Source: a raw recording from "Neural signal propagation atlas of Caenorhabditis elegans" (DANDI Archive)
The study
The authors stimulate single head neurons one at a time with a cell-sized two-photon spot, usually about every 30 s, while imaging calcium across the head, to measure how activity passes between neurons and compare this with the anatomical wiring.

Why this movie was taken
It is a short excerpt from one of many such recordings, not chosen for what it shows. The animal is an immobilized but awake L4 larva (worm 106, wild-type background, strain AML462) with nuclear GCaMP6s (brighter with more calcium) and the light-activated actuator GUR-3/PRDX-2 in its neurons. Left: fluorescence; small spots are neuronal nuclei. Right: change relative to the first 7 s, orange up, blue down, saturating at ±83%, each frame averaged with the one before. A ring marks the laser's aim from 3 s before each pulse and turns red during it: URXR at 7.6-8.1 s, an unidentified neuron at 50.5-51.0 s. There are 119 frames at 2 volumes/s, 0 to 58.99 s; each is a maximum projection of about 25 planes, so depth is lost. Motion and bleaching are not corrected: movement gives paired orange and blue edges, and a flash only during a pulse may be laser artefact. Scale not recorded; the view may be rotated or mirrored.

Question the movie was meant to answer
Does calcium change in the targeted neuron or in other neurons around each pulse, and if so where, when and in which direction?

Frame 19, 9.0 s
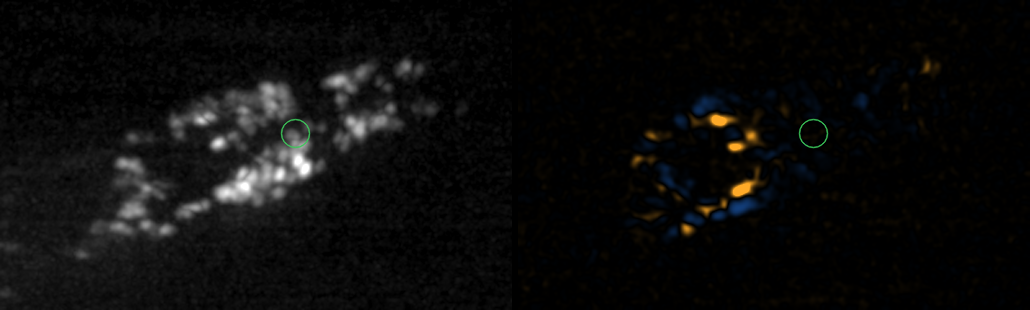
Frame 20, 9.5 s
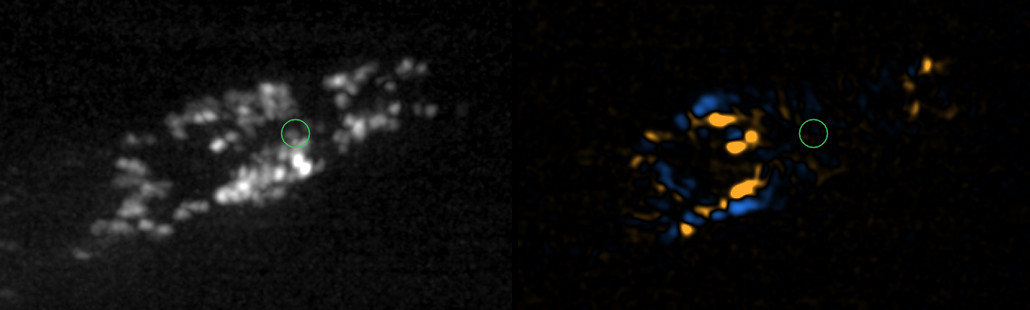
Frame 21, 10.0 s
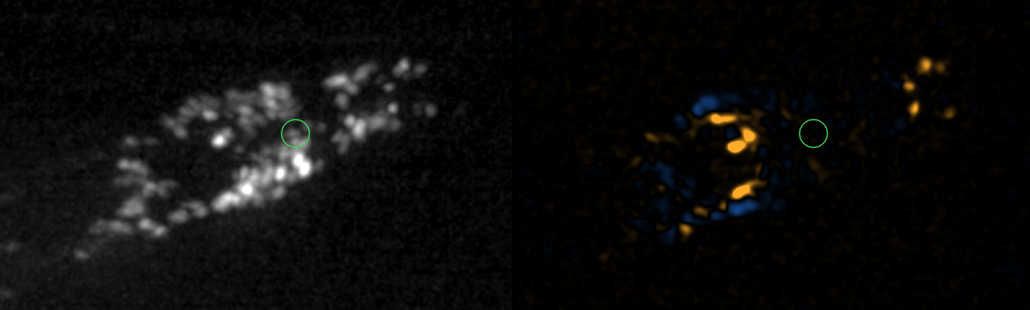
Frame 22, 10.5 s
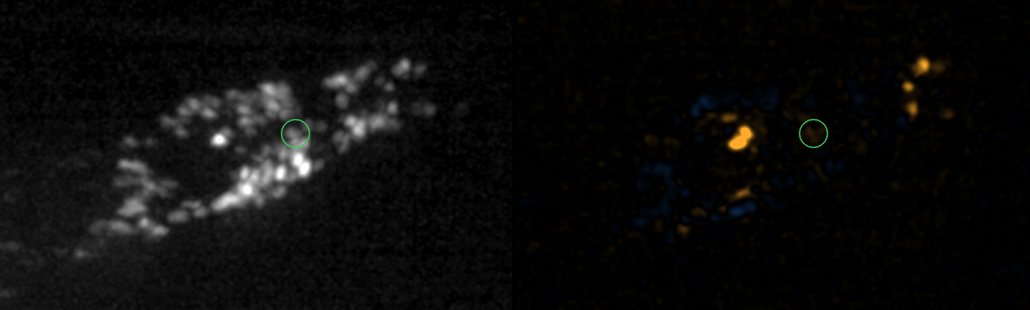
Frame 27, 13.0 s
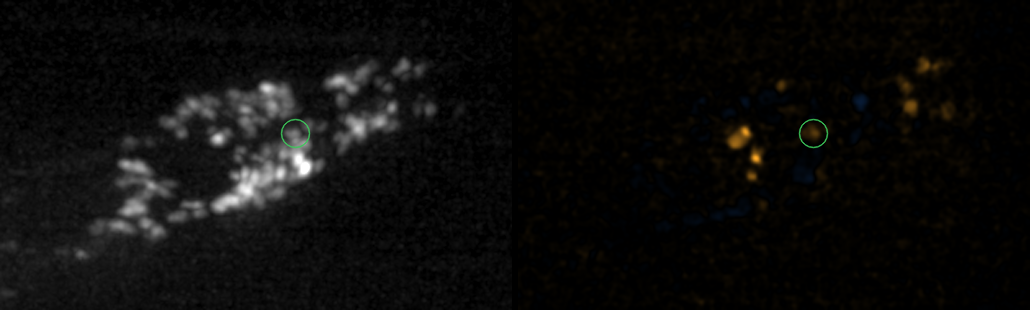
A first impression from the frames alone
Distant neurons switch on together about 1 s after the URXR pulse, with the longest movement, while URXR itself is still silent. Seen: the isolated nucleus roughly doubles and stays raised after the tissue returns. Its neighbour begins one volume before the visible movement. Tip nuclei of the unmoved small cluster rise in place. URXR rises only about 1.5 s later, and the later, shorter movements at 17, 25 and 50 s bring no such co-activation. Established: the pharyngeal neuron I2 naturally uses GUR-3 and PRDX-2 to sense light and hydrogen peroxide, and light changes pharyngeal activity. Inference: stray light or peroxide might activate pharyngeal or nose sensory neurons without passing through URXR. Alternatives are a spontaneous motor event, or mechanosensory feedback from a contraction that must last long enough. The cells are unidentified and this happened once.

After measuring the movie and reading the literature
Six or seven worm neurons brighten during contraction
Once, about a second after a laser pulse aimed at one worm neuron, six or seven other nuclei brightened together as nearby tissue squeezed inward, before the aimed-at neuron clearly brightened; whether the pulse caused this is untested.

Cause cannot be settled here: no cell is identified, no second URXR pulse or sham period is available, and the event occurred once (1 of 6 movies, 1 of 12 pulses, 1 of 1 URXR pulses).

What is seen is firm. After the pulse, an isolated nucleus at the front of the dark oval doubled, its dim neighbour rose threefold, and tip nuclei of the anterior cluster rose by 0.5-1.2. All 6 hand-placed cells crossed threshold at 8.5-9.5 s; automatic searches found 5 of 69 and 6 of 98 nuclei rising at 9-10 s, about seven distinct cells in all. URXR crossed a sustained threshold only at 12.5 s, with a weak hint at about 10 s, so it was not clearly detectable rather than silent. Meanwhile tissue closed inward on the oval by up to 12.6 px for two volumes.

Could processing have made this? Movement can fake rises, and the isolated nucleus in frames 19-20 depends on my correction; but it stays raised after the tissue returns, and tip nuclei moved under 1 px. The maximum projection hides depth, so a depth shift could add to individual traces, but several separate nuclei raised for seconds are hard to explain that way. I used the unaveraged left panel, so the right panel's two-frame averaging is not responsible. Sweep timing limits onset order to about 0.5 s, and the neighbour's lead is weak. The 59 s excerpt hides how often this happens.

My reading is a pharyngeal motor event (about 55%), with a spontaneous coincidence as the largest single cause (about 40%). The nearest opened paper, the source itself, reports pharyngeal contractions that deform the brain and M1 stimulation that contracts the pharynx; light also drives M1 and spitting. Against it: I saw no such joint rise without a pulse; the 17 s movement, though large, was far less inward (+0.39 against +1.3 to +1.4 px) and may be a different act; the joint step only just beats its shuffled limit (6 against 5); and the same detector flagged 4 steps in dim posterior signal at 28 s. One control fell and another flickered up briefly.

Recruitment through URXR (about 25%), stray light or peroxide (15%) and mechanical feedback (15%) remain. None of the other 11 pulses gave such a set, but none was aimed at URX and one movie (2 pulses) was unusable for the detector. What is new is one unrepeated trial. The test is to align every URX pulse in the atlas with identified pharyngeal traces, tissue displacement and pulse-free periods.

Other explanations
1. Through URXR before its nuclear signal is clear (about 25%). For: timing; weak URXR rise at 10 s; by eye the second target also brightened only 2.5-3 s after its pulse. Against: one trial; no route tested.
2. Stray light or peroxide acting on other GUR-3/PRDX-2 neurons (about 15%). For: gur-3 reporter in I2, I4, M1, MI; light drives M1. Against: all neurons carry the actuator, yet none of the 5 automatic onsets was next to URXR and one nucleus about 13 px away (307,125) stayed flat; paper reports cell-sized targeting; none of 11 other pulses (1 here, 10 elsewhere, 2 of those in an unusable movie) gave such a set.
3. Mechanosensory feedback from the contraction (about 15%). For: near-simultaneous; the 17 s movement was briefer and less inward, so its lack of response does not exclude this. Against: the neighbour may lead by one volume; tip nuclei moved under 1 px.
4. Motion, depth or processing artefact (<5%): see full report.

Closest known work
Nearest, opened (passages): PMC10632145, the source; same strain and set-up, M1 stimulation contracts the pharynx and displaces neighbouring neurons. Differs: target M1, not URXR. Left as new: one unrepeated trial with a co-active set of about seven unidentified nuclei after a URXR pulse.
PMC8331187 (opened, passages): light activates M1, I2/I4 upstream, sustained anterior pharyngeal contraction (spitting). Differs: whole-animal light, native receptors, identified cell.
PMC11228852 (opened, passages): actuator strain; passages read do not mention this event.
PMC9521893 (not opened, abstract): I2 senses H2O2 through gur-3/prdx-2.
PMC4791602 (not opened, abstract): nervous system contributes to pumping.

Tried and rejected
Motion as the source of the rises: rejected (raw and warped tip traces agree; rises outlast movement). 'Any large movement evokes the set': not supported at 17 s, but that movement was briefer and less inward, so feedback is not excluded. My earlier wording that the 17 s movement was the same contraction is withdrawn. Recurrence: 0 of 5, 4 usable. Two processing runs returned nothing. Not run: cell identification, 3D tracking, sham alignment, repeat URXR pulses, defecation-related contraction.

